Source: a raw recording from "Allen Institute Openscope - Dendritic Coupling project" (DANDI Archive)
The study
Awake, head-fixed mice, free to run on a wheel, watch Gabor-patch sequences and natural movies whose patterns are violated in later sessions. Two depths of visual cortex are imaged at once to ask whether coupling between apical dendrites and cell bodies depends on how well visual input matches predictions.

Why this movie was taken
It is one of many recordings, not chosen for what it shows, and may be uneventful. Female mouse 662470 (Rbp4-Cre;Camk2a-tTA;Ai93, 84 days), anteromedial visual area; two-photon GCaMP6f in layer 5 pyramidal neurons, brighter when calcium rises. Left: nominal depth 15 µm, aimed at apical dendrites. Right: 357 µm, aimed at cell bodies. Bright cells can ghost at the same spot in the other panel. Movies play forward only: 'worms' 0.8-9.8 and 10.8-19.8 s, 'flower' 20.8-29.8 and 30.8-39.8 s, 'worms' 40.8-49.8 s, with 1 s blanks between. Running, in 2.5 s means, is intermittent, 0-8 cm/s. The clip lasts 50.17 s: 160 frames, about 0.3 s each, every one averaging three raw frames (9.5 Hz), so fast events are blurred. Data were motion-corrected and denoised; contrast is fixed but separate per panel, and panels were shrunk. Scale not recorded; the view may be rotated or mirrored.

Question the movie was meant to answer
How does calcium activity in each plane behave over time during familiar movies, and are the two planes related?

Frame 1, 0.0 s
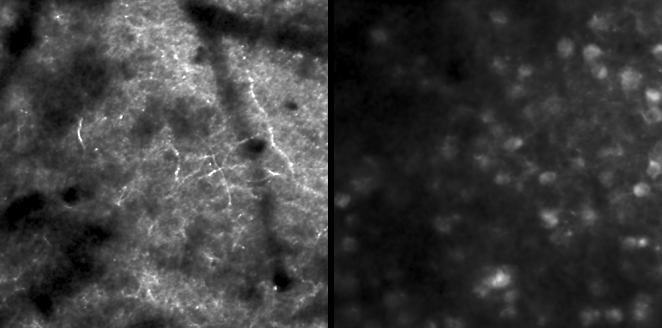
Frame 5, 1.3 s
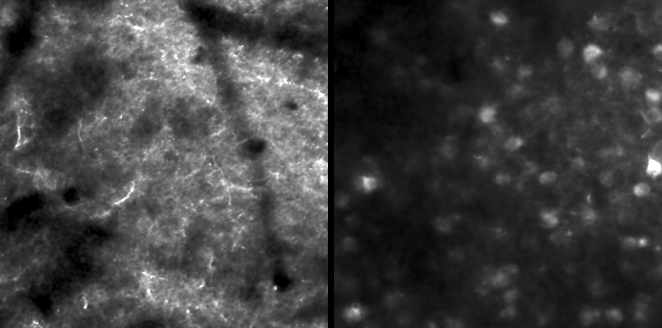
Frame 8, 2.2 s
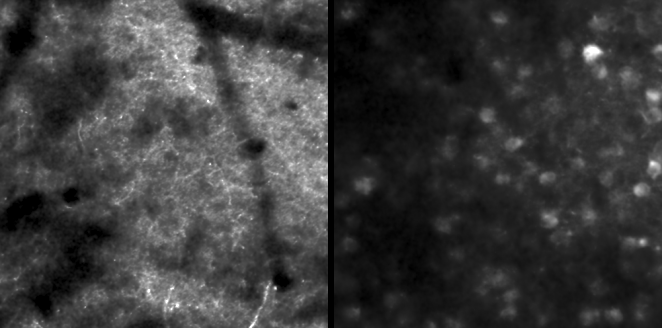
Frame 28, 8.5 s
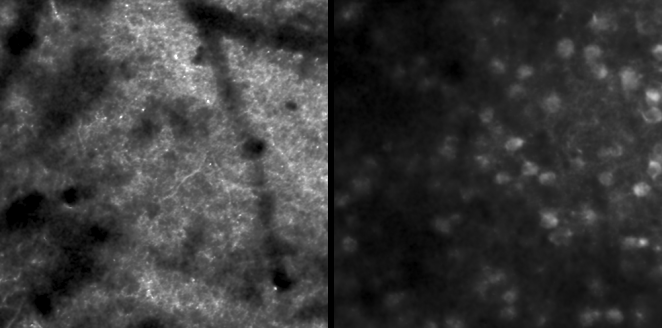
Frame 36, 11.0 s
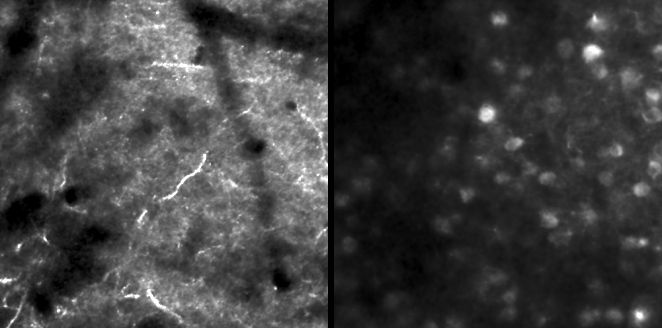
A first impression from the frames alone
The same two tuft structures and a soma meet at 0.0 and 47.0-47.3 s, but the soma also fires with the tuft dark. Frames: the curved branch and fork are bright together at both ends of the clip, with the lower soma bright at 0.0 s and rising weakly near 47.0-47.3 s. The same soma is clearly bright at 21.5-21.8 and 24.9 s without them. Tuft brightness therefore does not simply scale with somatic brightness. Established knowledge: layer 5 somatic events can fade before the tuft. Inference: this may be one cell with gated coupling, or two cells sharing input. The gate does not look movie-locked here.

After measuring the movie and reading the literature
A nerve cell's tuft sits out some firing
In an awake mouse, surface dendrite branches lit up with 3 of 5 flashes of one deep cortical cell body and stayed dark in the other 2, although those 2 were bright; one branch flashed with the same cell body again two weeks later, but no physical connection has been shown.

A layer 5 pyramidal cell's apical dendrite ends in a tuft under the pia. Somatic firing may or may not ignite calcium there. The first reader saw a curved branch and a fork light with a deep soma at both ends of the clip, and the soma firing alone between.

What cannot be tested comes first: there is no z-stack, so no connection is shown, and spike rates are unknown.

The pattern is real. The tuft image at 47.0-47.3 s matches 0.0 s at r 0.84, and frames at 21.5-25.2 s at about -0.1. Of five soma events, the curved branch lights in three and is dark in two, at 21.8 and 24.9 s; those reach 68% and 84% of the 47.3 s peak, while the tuft stays at zero where proportional scaling predicts over 30 noise units. One correction: the soma is not weak at 47 s; one frame later it has its largest event.

Are they one cell? This clip alone does not say. The soma ranks first of 55 sources, yet a quarter of time-shifted controls find some source as good. An independent session helps. Two weeks later, in the same field, the same soma ranks first of 41 and no shift of 150 does as well; a fair displaced-mask search gave 2 of 250, both near a crosstalk ghost. I infer about 75% for the curved branch and 65% for the fork. Against this, one weak branch peak in that session had no soma event.

The failures come from the same footprint (r 0.99 at 24.9 s, 0.95 at 21.8 s). Branch shape and position exclude crosstalk. Denoising, averaging and the short excerpt could hide weak events and limit counts, but hardly erase events of the predicted size.

At 16.7 s a soma event a third the size of the larger failure came with the curved branch but not the fork. For the branch, size alone therefore predicts poorly; for the fork, a simple size threshold still fits. Both 'worms' events lit the branch and neither 'flower' event did, so 'not movie-locked' is unproven; four events with running confounded prove nothing either way.

The failure is counted in one cell. A scan of six movies was near chance (12 of 428 pairs against about 4 expected).

The record reports none of this, and no paper on the dandiset was found. PMC6974354 already describes somatic events, some large, that fade before the tuft, and rare branch-specific ones. What remains is a new setting and a re-found pair, not a new mechanism.

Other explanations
1. Two neurons sharing input, the tuft belonging to another, perhaps unseen, cell. For: no anatomical link; 25% shift null in the main clip; fork dark at f54; one branch peak without soma. Against: independent session (0 of 150 shifts). About 20-25%.

2. Two overlapping somata, one owning the tuft. For: f70 footprint r 0.95. Against: f80, the larger failure, r 0.99 with f151. About 7%.

3. Ordinary amplitude-dependent attenuation as the sole cause, within one cell. For: both failures are smaller than f151 (68% and 84% of its peak) and no failure exceeds a whole-tuft event. The fork does follow size: lit at 0.336 and at f1 (0.315), dark at 0.281 and below. Against: curved branch lit at 0.095. About 30%; overlaps with the best explanation.

4. Crosstalk. Against: branch shape, over 100 px from the soma, dark while the soma is bright at f70/f80. Under 2%.

5. Processing (denoising, averaging of three raw frames, a 160-frame excerpt). It could hide very brief or weak tuft events and blur timing, and the excerpt leaves few events and cuts f1. It is unlikely to delete a tuft event of 0.17-0.19 while keeping the soma event. Lateral drift is excluded at these frames; a brief focus change in the tuft plane is not fully excluded, though sharpness at f70/f80 (0.018-0.019) is not reduced from quiet frames (0.0165). About 5%.

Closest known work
NEAREST, opened: PMC6974354 (Francioni 2019). Same: layer 5 soma and tuft calcium in awake mice; about 40% of somatic events fade before the tuft; relatively large somatic and trunk transients undetected distally are described (text to Fig. 3B-C; the captions of Videos 1-2 suggest they show such events); rare branch-specific events limited to the smallest amplitudes, like f54. Different: V1, gratings or darkness, mainly GCaMP6s, compartments assigned to individual neurons; no effect of stimulus or locomotion on coupling.

LEFT AS NEW: only the setting (AM, natural movies), one putative pair re-found after 14 days, and one small event that recruits a branch when two larger ones do not.

PMC13050696 (passages): review of variable back-propagation with branch-specific and trial-to-trial failures. PMC10860604 (passages): context-dependent coupling discussed, not tested within cells. PMC13537764 (passages): frontal tufts and somata; independent hemi-trees by citation. Beaulieu-Laroche 2019: cited inside these, not opened.

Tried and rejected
Pairing from the main clip alone: rejected as sufficient (25% of shifts as good).

Generality across cells: scan near chance (12 of 428 against about 4; 1 of 69 in the main movie); not claimed.

Earlier displaced-mask null in the later session (0 of 400) used a position tuned on the data; replaced by a fair search (2 of 250).

Tuft leading the soma at 47 s: half-rise about 0.55 frame (0.17 s) earlier; not claimed, because thin dendrites may report faster and data are denoised and averaged by three.

Deep process at (235,144) as the apical trunk: r 0.50, but bright at f51-55 with the fork dark and on before the tuft at f149.

Segment (172,70): active from f50 and at f149, a different source; excluded from the core.

f104: the small core signal is probably a round crosstalk ghost beside a tuft segment; excluded.

